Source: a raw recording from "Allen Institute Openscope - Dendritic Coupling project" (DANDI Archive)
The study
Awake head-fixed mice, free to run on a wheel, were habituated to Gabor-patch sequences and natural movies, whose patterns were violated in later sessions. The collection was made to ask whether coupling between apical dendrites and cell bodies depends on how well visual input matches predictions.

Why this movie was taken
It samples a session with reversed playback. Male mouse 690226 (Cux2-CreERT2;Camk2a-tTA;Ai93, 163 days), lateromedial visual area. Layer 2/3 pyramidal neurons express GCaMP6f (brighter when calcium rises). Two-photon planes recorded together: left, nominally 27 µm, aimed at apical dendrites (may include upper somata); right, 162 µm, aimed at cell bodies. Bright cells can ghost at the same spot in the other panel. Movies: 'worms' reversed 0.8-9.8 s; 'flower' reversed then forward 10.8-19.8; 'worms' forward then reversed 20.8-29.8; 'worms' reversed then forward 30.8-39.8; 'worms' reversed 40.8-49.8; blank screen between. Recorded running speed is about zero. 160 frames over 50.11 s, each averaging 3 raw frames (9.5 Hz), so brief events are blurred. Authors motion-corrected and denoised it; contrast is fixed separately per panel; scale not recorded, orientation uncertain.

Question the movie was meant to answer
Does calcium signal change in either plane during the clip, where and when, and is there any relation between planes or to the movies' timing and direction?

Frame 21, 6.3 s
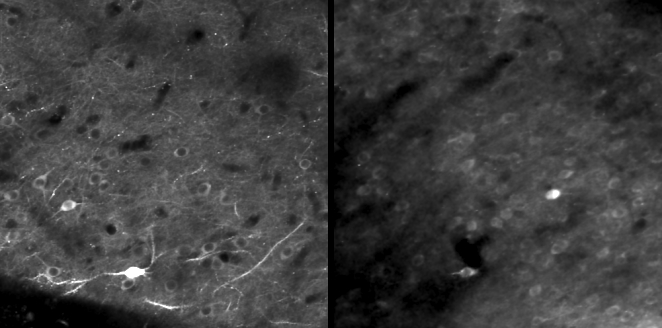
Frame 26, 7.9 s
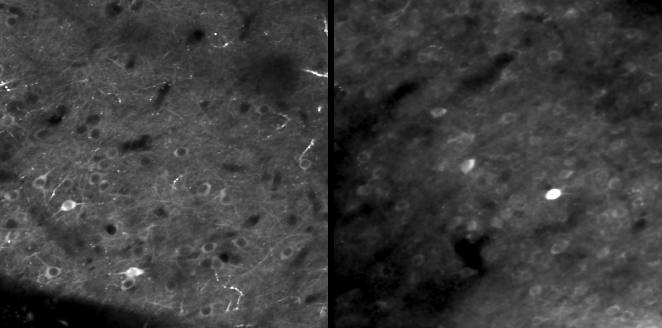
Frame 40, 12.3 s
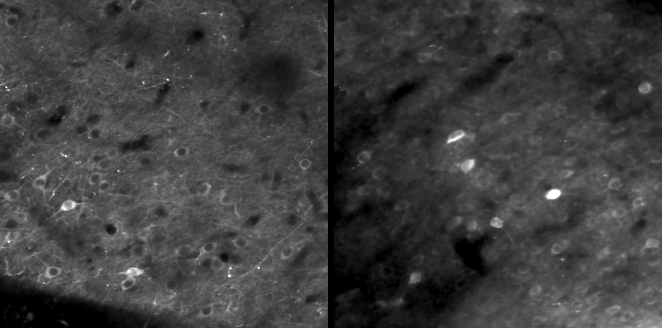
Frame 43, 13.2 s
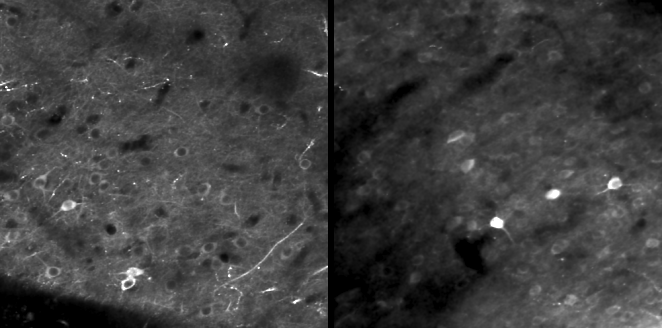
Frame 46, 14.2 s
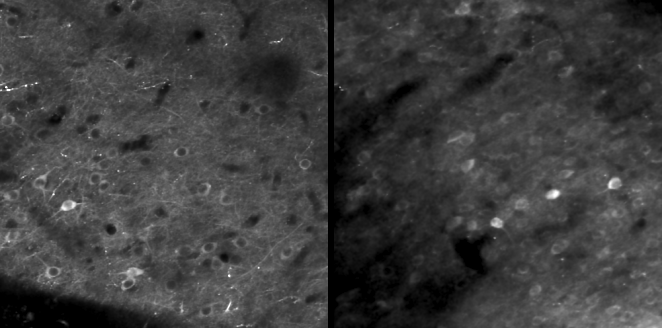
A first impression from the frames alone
The thick edge-dendrite group may fire at repeating latencies after reversed 'worms' onset. Seen (frames and notes): within the clips starting at 0.8, 30.8 and 40.8 s, this group flares at 2.2-2.8 and 4.7 s, at 34.4-35.3 s, and at 42.5-42.9 and 43.8-44.8 s. Measured from clip onset, an event at about 3.5-4 s occurs in all three clips (weak in the first), and one at about 1.5-2 s occurs in two. In the clip that starts forward (20.8 s), the notes report no such flare during the early forward half. The summary says movie timing is not clearly followed, but it never aligned this group by clip onset. Inference: feedback or sensory input tied to particular reversed content could drive this dendritic tree. Against it: the 8.5 s event has no counterpart near 48.5 s, the group also fires in the flower movie and in a blank, and with about a dozen events of up to a second, chance overlap is quite possible. The half-reversed clip may also not share frames with the fully reversed ones.

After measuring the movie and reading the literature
Dendrite flares not shown to follow reversed movies
A branched dendrite at the edge of the picture flares as one unit 12 times in 50 seconds; its flares do not match closely when the same reversed film is shown twice, it also flares next day with no film, and five clips are too few to say whether the film drives it loosely.

What cannot be settled comes first. Whether this dendrite is loosely driven by the reversed 'worms' film needs many repeats and the displayed frames; this recording has 4 'worms' clips, and no other opened movie shows this dendrite with that film.

The bright forked dendrite at the tissue edge flares 12 times in 50 s, together with thin branches up to roughly 150 pixels away. One neuron is the simplest source, but no soma was found. Frames are neither repeated nor shifted, and saturation is at most 7.5% of its pixels. Three-frame averaging blurs onsets to about 0.3 s and could not make the flares.

The reader's times are right: 3 of 3 reversed-first clips have a flare peaking at 3.6-4.2 s. Tight repetition is not there. The two identical reversed clips have onsets at 1.40, 3.73, 7.29 s and 1.71, 2.91, 6.59 s, and correlate at 0.02. The three-clip similarity is what time-shifted traces give (p=0.23), the reader's common-latency measure gives p=0.08-0.16, and random events give so close a triple in 10-20% of draws.

Those tests have limited reach. They catch an exact copy of the trace (p 0.025-0.038), are borderline at one frame of jitter and miss two. When onsets are instead matched in order, the two fully reversed clips agree within 0.82 s more closely than most random draws (p 0.026-0.056), and adding the third clip gives 0.009-0.022. I built that measure after seeing the numbers, so it is a reason not to close the question rather than evidence of driving.

Other evidence is mixed. For independence: the dendrite also flares in 'flower' and a blank, and next day under Gabor patches it gives 6 peaks, the largest as tall as any here, with a 12 s quiet stretch. That weakens the case that silence during the forward-first clip needs a visual cause. Against independence: it was twice as active with movies (12 versus 6, p=0.24) and more active in reversed than forward periods (p=0.15), though the reversed half of the forward-first clip was silent.

As a control, 1 of 315 regions, a deep soma, peaks about 6 s into 4 of 4 'worms' clips, beyond all 200 shuffles; the dendrite scores -0.09 on that measure.

I favour ordinary tree-wide events aligned by chance (70%), with loose movie driving at 22%. Widespread correlated tuft transients are known for layer 5 cells; what remains is one example in a layer 2/3 line in LM.

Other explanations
1) Loose visual drive by 'worms' content, jitter 0.5-1 s: about 22%. For: ordered-onset match; r=0.57 between the reversed-forward clip and the second reversed clip in the first 4.5 s. Against: both correlate only 0.07-0.08 with the first reversed clip; measures post hoc.
2) Reversed playback as such: about 4%. Reversed above forward (p=0.15), but the reversed half of the forward-first clip is silent (-0.014).
3) Arousal or eye movement: about 3% as a timing cause, untestable here; running is zero.
4) Crosstalk: under 1%. Only about 37 right-panel pixels follow the group; over the whole group mask the right panel rises at 0.009 of the left in raw units, r=0.07. The faint copy sits where the dendrite is brightest, so the direction left to right is the likelier.
5) Processing artefact: under 1% for the flares. Neighbouring cells flare at other times and the signal follows branch shapes. Authors' denoising could spread signal slightly in time or along correlated pixels. Averaging 3 raw frames blurs onsets to about 0.3 s, too little to create flares or to hide the 0.7-0.8 s mismatches.

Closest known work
Nearest: PMC6974354 (opened, selected passages): L5 tufts in V1 show tuft-wide correlated transients (r=0.92) in darkness and during gratings. Same: many branches flare together across stimulus conditions. Differs: L5, V1, reconstructed cells. Left as new: only that a similar pattern is seen for one dendrite group in an L2/3 line in LM.
PMC8397750 (opened, selected passages): V1 somata answer repeated natural movies with sparse, temporally precise but stochastic episodes. Same: the kind of locking sought, including unreliable episodes. Differs: somata, many repeats, no reversal in the passages seen.
PMC10860604 (opened, selected passages): L2/3 and L5 somata and apical dendrites evolve differently in responses to pattern violation. Differs: V1, Gabors and moving squares.
PMC10192216 (opened, selected passages): descriptor of that earlier set; segmentation can join discontinuous dendrite segments. No single-dendrite latency claim in the passages seen.

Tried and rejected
Positive derivative instead of dF/F: no locking (p=0.09-0.53). Lag scan between the two reversed clips: r=0.77 only at a lag of -1.6 to -1.9 s, so not onset-locked. Population repeat reliability: left p=0.06, right p=0.44. The dendrite's repeat r is at the 53rd percentile of 315 ROIs. Automatic registration between sessions failed on a library argument; the field was matched by eye and by a same-shaped correlation map. A check failed on a syntax error and was rerun as a check. No matching deep soma beyond the ghost (next best r=0.32). Earlier wording that the dendrite fires 'in the same way' next day was withdrawn: 6 peaks against 12. Side lead, post hoc, not pursued: soma at (230,140), about 6 s after onset in 4 of 4 'worms' clips.

